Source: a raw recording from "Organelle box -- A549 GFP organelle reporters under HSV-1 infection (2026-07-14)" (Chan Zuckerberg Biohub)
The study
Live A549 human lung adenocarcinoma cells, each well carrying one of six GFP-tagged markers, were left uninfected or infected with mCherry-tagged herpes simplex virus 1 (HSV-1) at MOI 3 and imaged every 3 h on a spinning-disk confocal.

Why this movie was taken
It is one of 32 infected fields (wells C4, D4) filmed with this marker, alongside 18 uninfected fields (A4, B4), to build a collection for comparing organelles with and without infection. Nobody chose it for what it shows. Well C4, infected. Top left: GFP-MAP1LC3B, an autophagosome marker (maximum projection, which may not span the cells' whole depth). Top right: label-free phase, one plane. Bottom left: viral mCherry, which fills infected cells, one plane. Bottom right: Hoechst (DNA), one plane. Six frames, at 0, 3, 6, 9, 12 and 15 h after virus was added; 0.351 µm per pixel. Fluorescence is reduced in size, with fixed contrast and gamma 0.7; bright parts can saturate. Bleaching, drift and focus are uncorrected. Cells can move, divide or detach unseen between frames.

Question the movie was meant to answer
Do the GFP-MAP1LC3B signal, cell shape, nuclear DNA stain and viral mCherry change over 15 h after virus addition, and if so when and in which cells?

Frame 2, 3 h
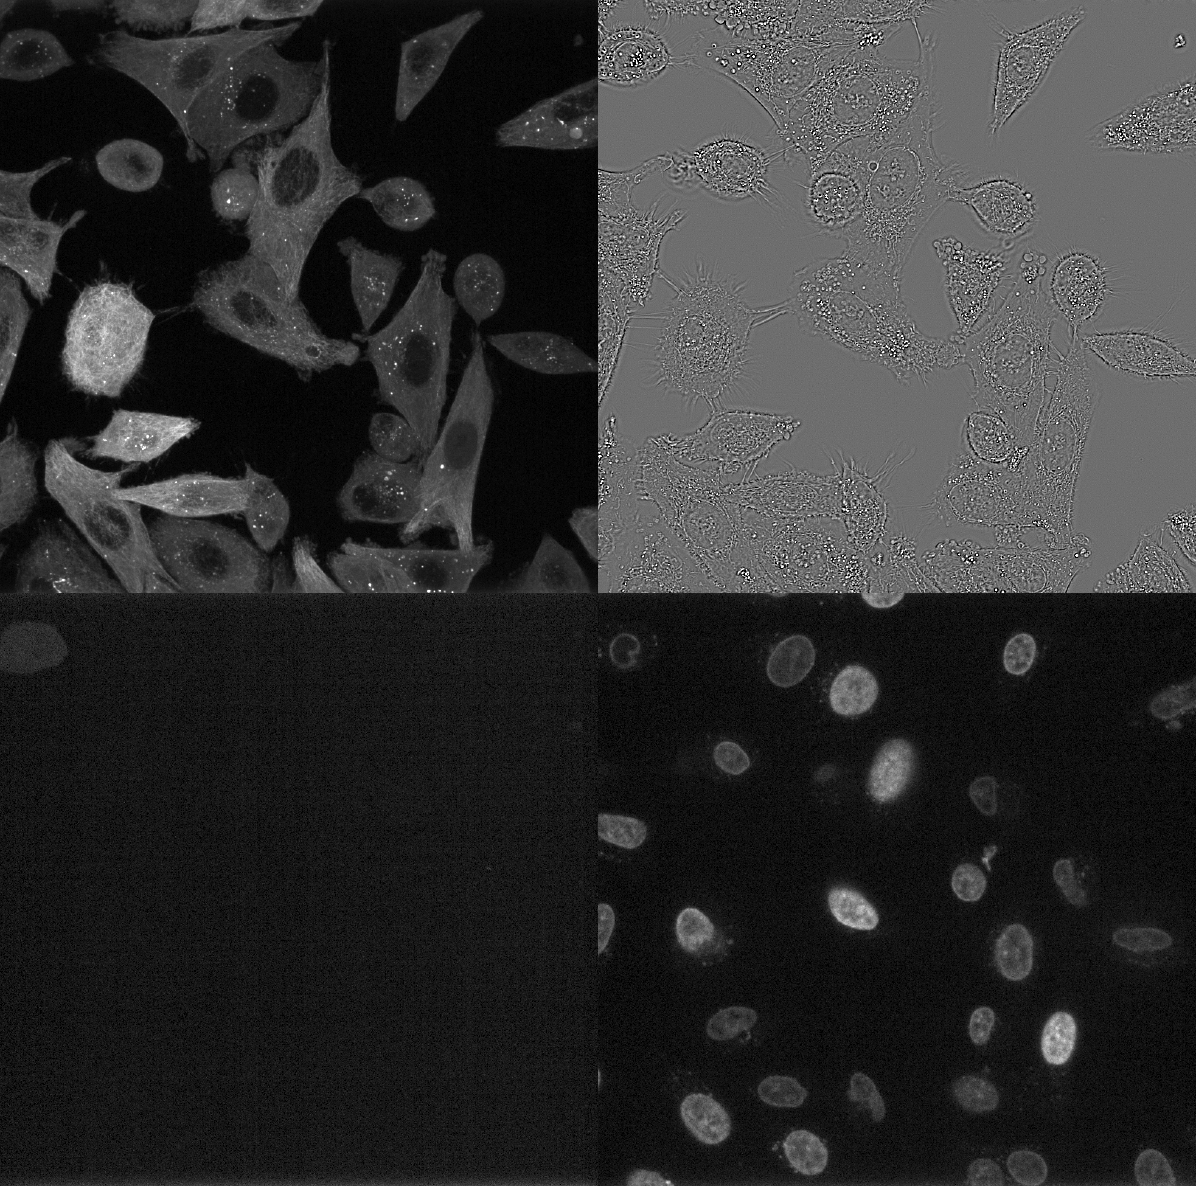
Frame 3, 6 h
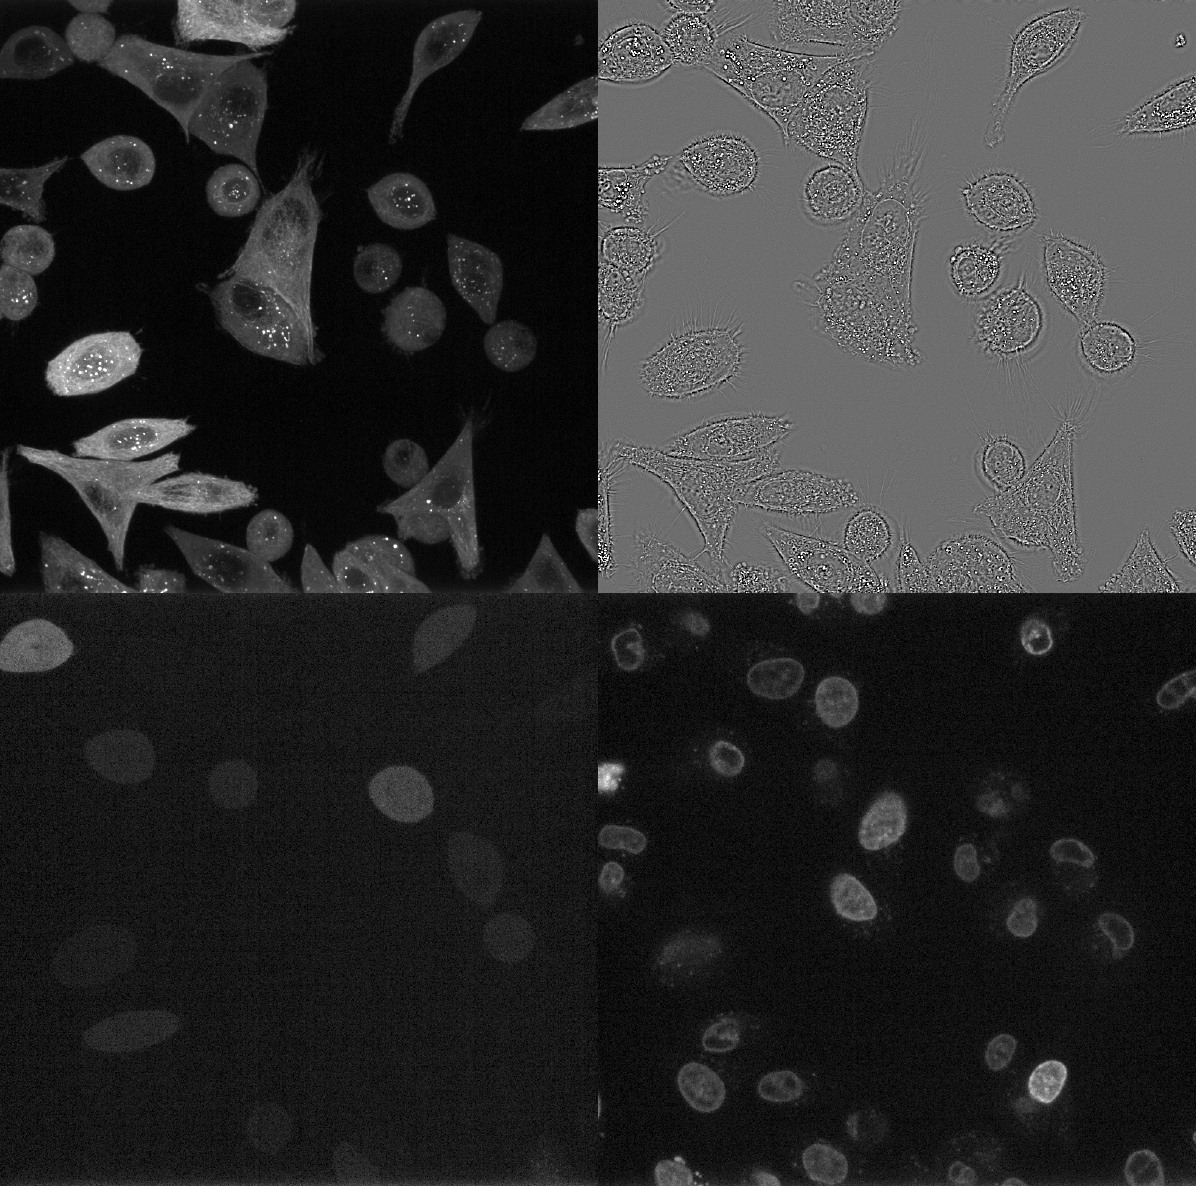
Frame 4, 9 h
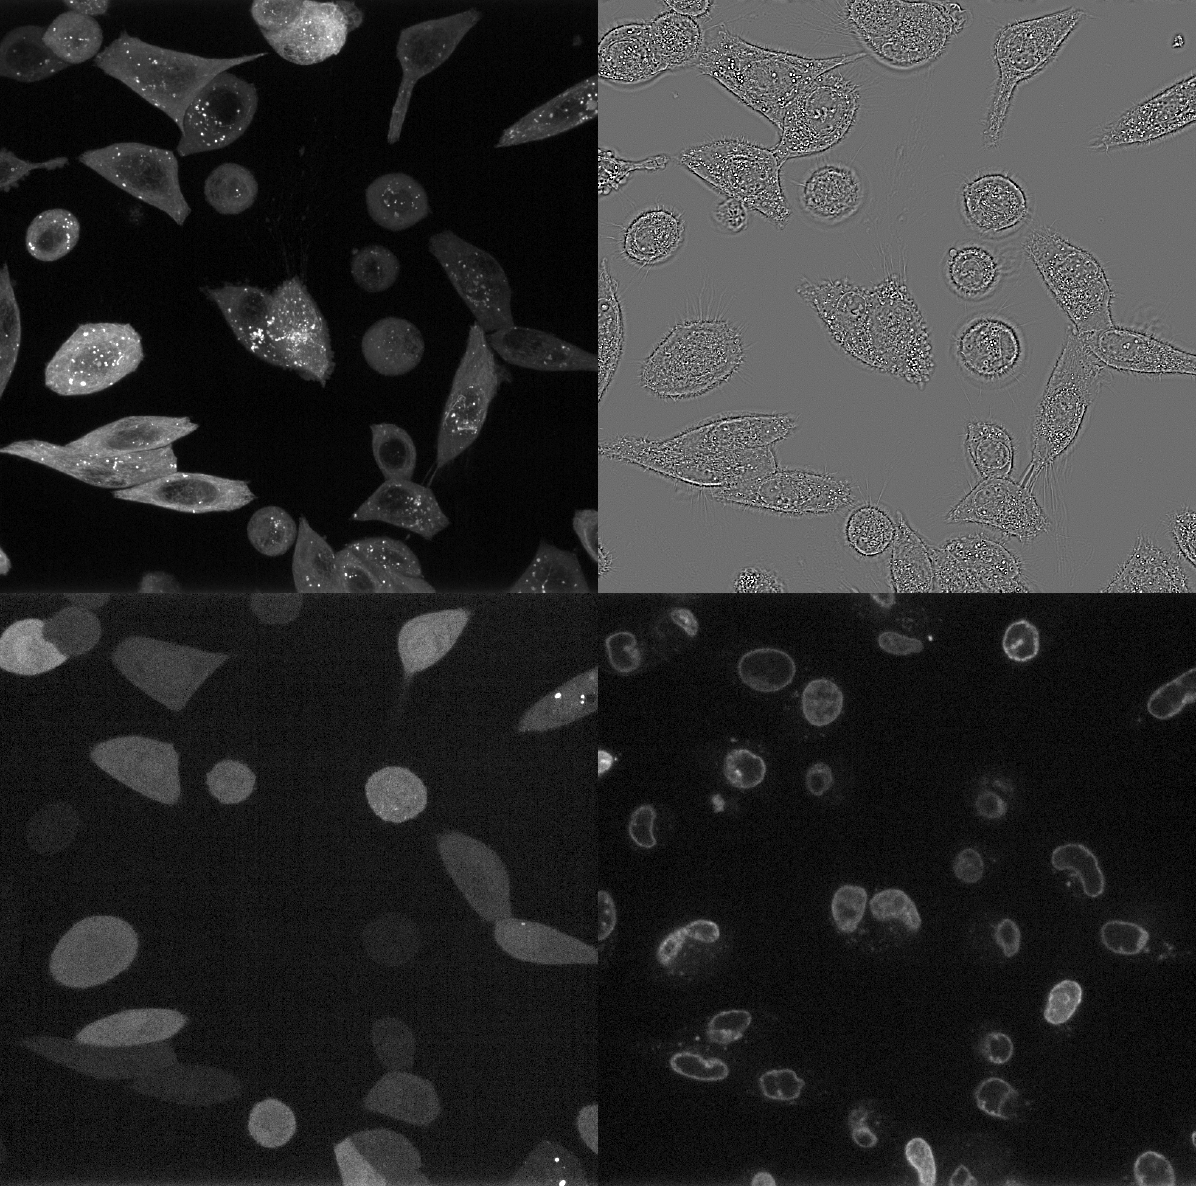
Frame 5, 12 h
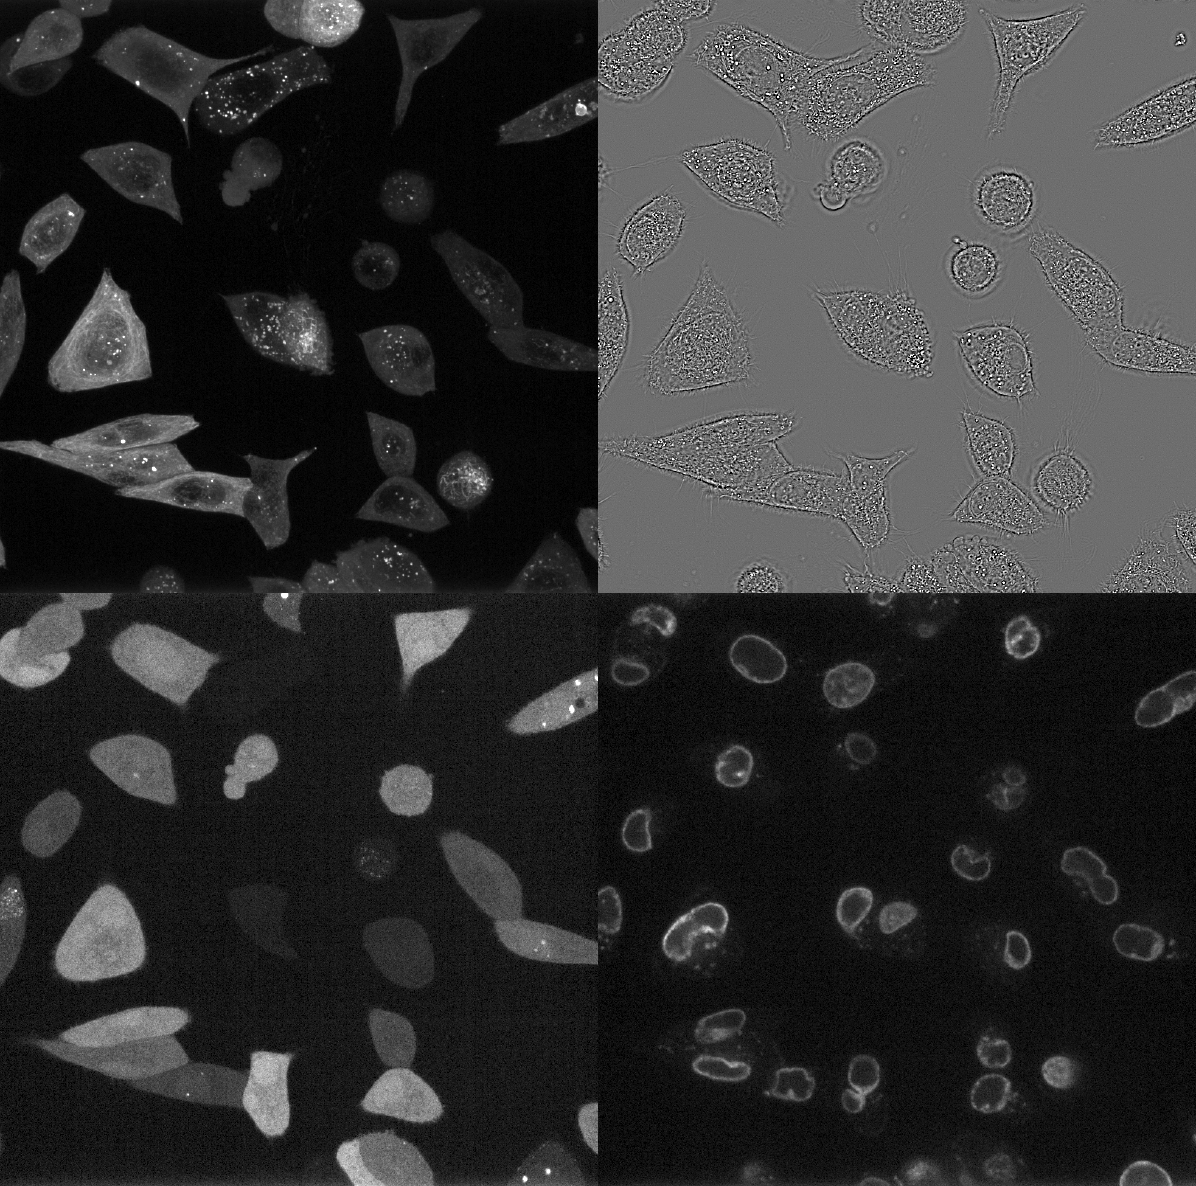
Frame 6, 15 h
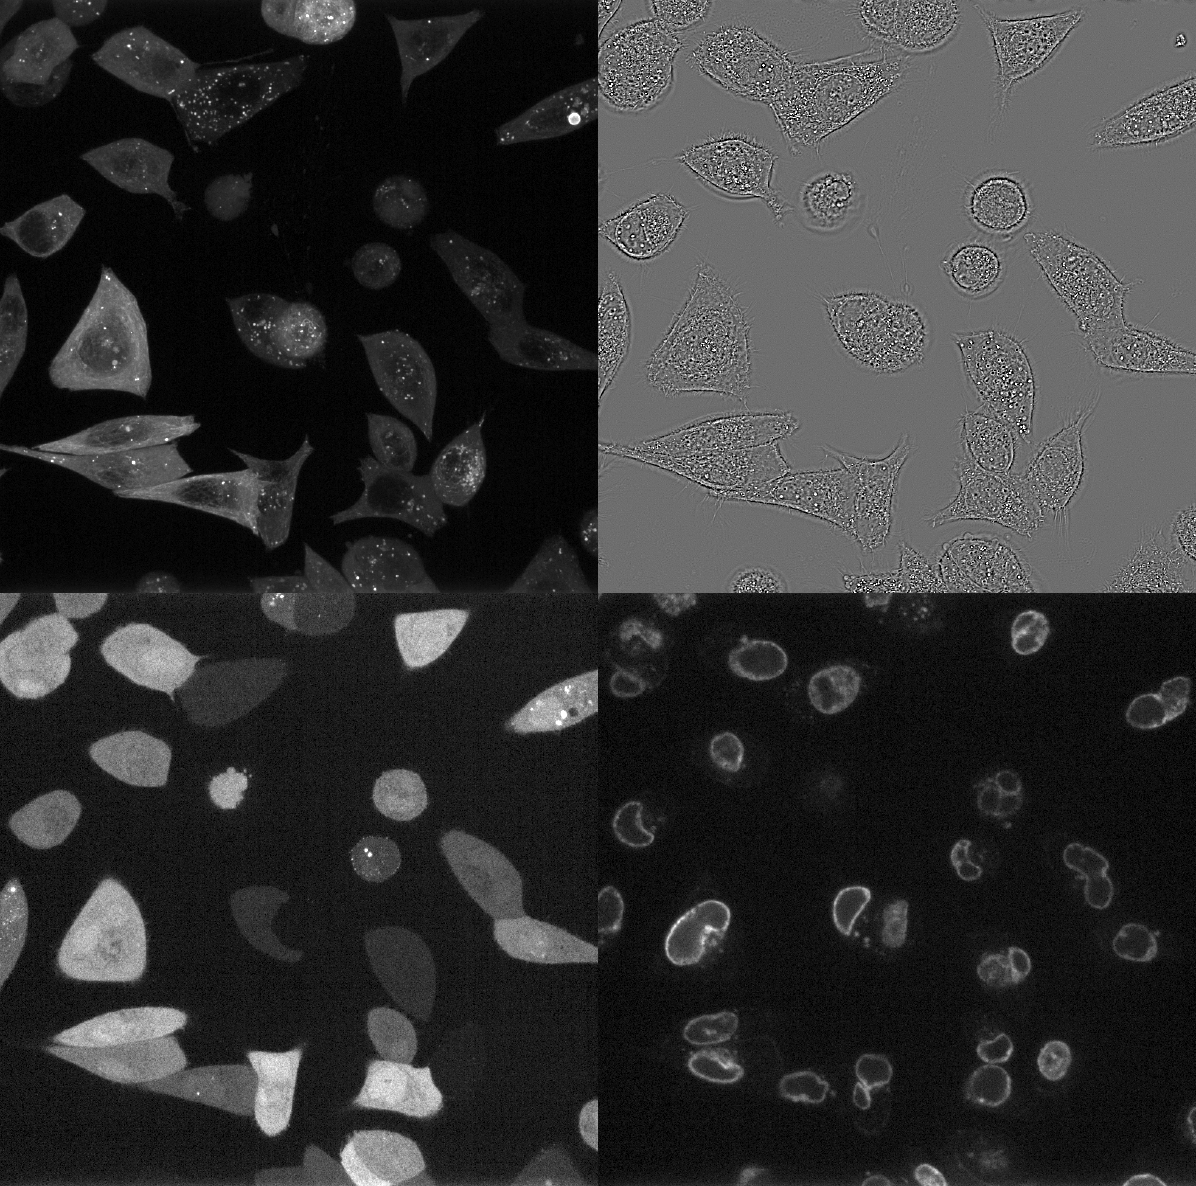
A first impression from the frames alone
Late cells show dense LC3B puncta before or at the onset of detectable mCherry, then differ in whether they lose them. Seen: a central cell gains large clustered puncta at 6 h and both central cells are densely punctate at 9 h, while both are mCherry-negative. The spindle cell has dense puncta at 9-12 h, before faint mCherry at 15 h. The upper-left neighbour is densely punctate while barely positive. The central cell that converts then loses many puncta, whereas the spindle cell and upper-left neighbour keep theirs. Established: HSV-1 ICP34.5 can restrain autophagosome formation through Beclin 1, and blocked clearance can also raise puncta. Inference: these could be cells in a silent early infection whose autophagy response is later suppressed, bystanders responding to neighbours, or cells whose active autophagy delays infection. The time order within single cells is more informative than the end-point anticorrelation, but few cells are involved.

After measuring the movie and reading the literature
Autophagy-marker spots rise as viral signal appears
In herpes-exposed lung cells, bright autophagosome-marker spots increased in about 50 of 68 cells during the 3 hours in which each cell first showed viral fluorescence, but a general surge before that signal in slow cells was not supported once cell shrinkage was considered, and the claimed split into cells that lose or keep spots does not hold.

LC3B coats autophagosomes, so bright GFP-LC3B dots mean more autophagosome formation or slower clearance; this movie cannot tell which. The first reader saw dense dots in late-converting cells before viral mCherry, then a split between cells that lose and keep them.

The test that would turn the first part into a rule came out against it. Late and never-positive cells, followed from 3 to 9 h while negative, raise the share of their GFP in dots in 13 of 16 cases, but total dot signal rises in only 6 of 16 and the number of bright dots in 8 of 16. These cells shrink and their projected GFP falls meanwhile, so the share can rise without more dots. Over all cells, dot signal falls in the interval before onset (16 of 55 up).

The named cells are real. Crescent, spindle and upper-left neighbour each have raised dots before or at first mCherry, and the round central cell surges (10 to 32 bright dots) without ever turning positive. Qualifications: the crescent's bright-dot count drops at 9 h, and the spindle's dot signal only regains its 0 h level. The later split fails: crescent and upper-left neighbour both fall after their peak, and the spindle has no later frame.

What repeats is a rise coupled to onset. In the 3 h interval ending in a cell's first positive frame, dot share rises in 53 of 68 cells, total dot signal in 50 and dot number in 49, in all four infected fields and more than shuffled onset times give. It holds in cells of stable area (16-17 of 23), so shrinkage within the projection is an unlikely cause, though unequal depth coverage remains possible. It is weak in the 16 late-onset cells alone (11-12 of 16). Linked uninfected cells stay flat (24 of 54 up from 3 to 9 h). Order within the interval is not resolved.

The best reading, in part inferred, is an LC3 response coupled to early viral expression. A silent infection may explain individual late cells, but a bystander response is not excluded and infection was not stained. Autophagy delaying infection is unlikely, because dots at 0-6 h do not predict onset. After onset dot signal falls along with GFP itself, so suppression by ICP34.5 is untested.

The record reports no such analysis. The nearest paper opened, PMC9655901, reviews early HSV-1-induced autophagy followed by viral restraint; PMC6401484 shows LC3 clusters in antigen-negative neurons with the same doubt about undetected infection. What is left as new is the alignment to each A549 cell's own onset. Deciding tests: ICP4/ICP0 staining at 6-9 h, a tandem flux reporter with bafilomycin, and conditioned medium.

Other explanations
1. Bystander response in infected wells (about 15%, for the negative cells). For: the round central cell surges (n30 10 to 32) and stays negative; share rises 6 to 9 h in 5/6 never-positive cells, n30 in 4/6. Against: only 6 cells; some may be infected below detection. Not excluded; needs conditioned medium, UV-inactivated inoculum or ICP4/ICP0 stain, none available.
2. Contraction and the maximum projection (about 10% for the onset rise, about 50% for the late cells' rising share before onset). For: spot signal is flat while area and projected GFP fall; the stacked depth of a contracting cell is unknown. Against: within late cells, contraction does not track the rise (rho -0.04, -0.09, -0.15); 5/5 not contracting at 3 to 6 h still rise in share; area-matched late-negative cells exceed uninfected ones at 9 h (3.1 v 0.6%, n 14 v 20, p 0.002) and 12 h (3.3 v 0.7%, n 9 v 26, p 0.0002), but not clearly at 6 h (p 0.055).
3. Active autophagy delays infection (about 5%). Later onset goes with higher share at 9-12 h (rho 0.39, 0.53), but not at 0, 3 or 6 h (0.04, 0.10, -0.01). Needs ATG5 loss.
4. Generic imaging or time stress (about 5%). Uninfected wells flat; onset-specific by permutation. Mock inoculum untested.

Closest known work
Nearest: PMC9655901 (opened), review: autophagy usually stimulated early in HSV-1 infection, often needing viral gene expression, then restrained by ICP34.5 and Us11, depending on cell type. Same: a rise near the start of infection. New here: only the alignment to each A549 cell's own reporter onset.
PMC6401484 (opened): LC3-GFP clusters mainly in HSV-1 antigen-negative neurons near infected ones, linked to interferon and delayed completion; authors raise infection below detection. Same: LC3-rich virus-negative cells and the same ambiguity. Differs: mouse ganglia, fixed, days.
PMC11311385 (opened): early xenophagy activation with falling LC3-I/II from 4-8 h in H4 cells, by blot. Same: early response and falling LC3. Differs: population, no single-cell order.
PMC12294389 (opened): cytoplasmic GFP-LC3B puncta in HSV-1-infected cells at 6 h; warns of GFP-LC3 aggregates. Fixed.
PMC6570482 (opened): heterogeneous onset and abortively infected cells driving the antiviral programme at MOI 2; no LC3 in the passages read.
PMC5671993 (abstract only): onset varies by >3 h between cells. PMC5676043 (abstract only): 400 YFP-tagged host proteins tracked in HSV-1-infected cells; LC3 not checked.

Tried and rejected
Fate difference after onset: rejected. General absolute rise before onset: not found, over all cells (16/55) or late cells (6/16 at 3 to 9 h; 11/21 at 6 to 9 h). Post-onset clearance: absolute measures fall (23/69 up), share does not clearly (27/69), GFP dims. Early puncta predicting late onset: no correlation at 0-6 h. Contraction tracking the share: no correlation, but it is not eliminated for late cells because absolute spot signal is flat. Onset cut-offs 1.2, 2, 5 and 10 all retain the onset rise (weaker at 10, p 0.04 and 0.026). Early-onset cells that contracted at 0-3 h: 5/11 rose. Cross-section by mCherry: median n30 at 12 h negative 8, low 10, high 2, uninfected 1, biased by GFP dimming. In uninfected fields linking was automatic (nearest nucleus), in infected fields by hand and not blinded. B_4_5 is near confluent, so its background is less certain. Some 0-3 h links are missing (including the central pair) and some masks merge or split; mCherry is one plane, GFP a maximum projection of unknown depth, 3 h apart. Untested: flux, ICP4/ICP0, ATG5, Beclin 1-binding mutant, conditioned medium, mock inoculum.

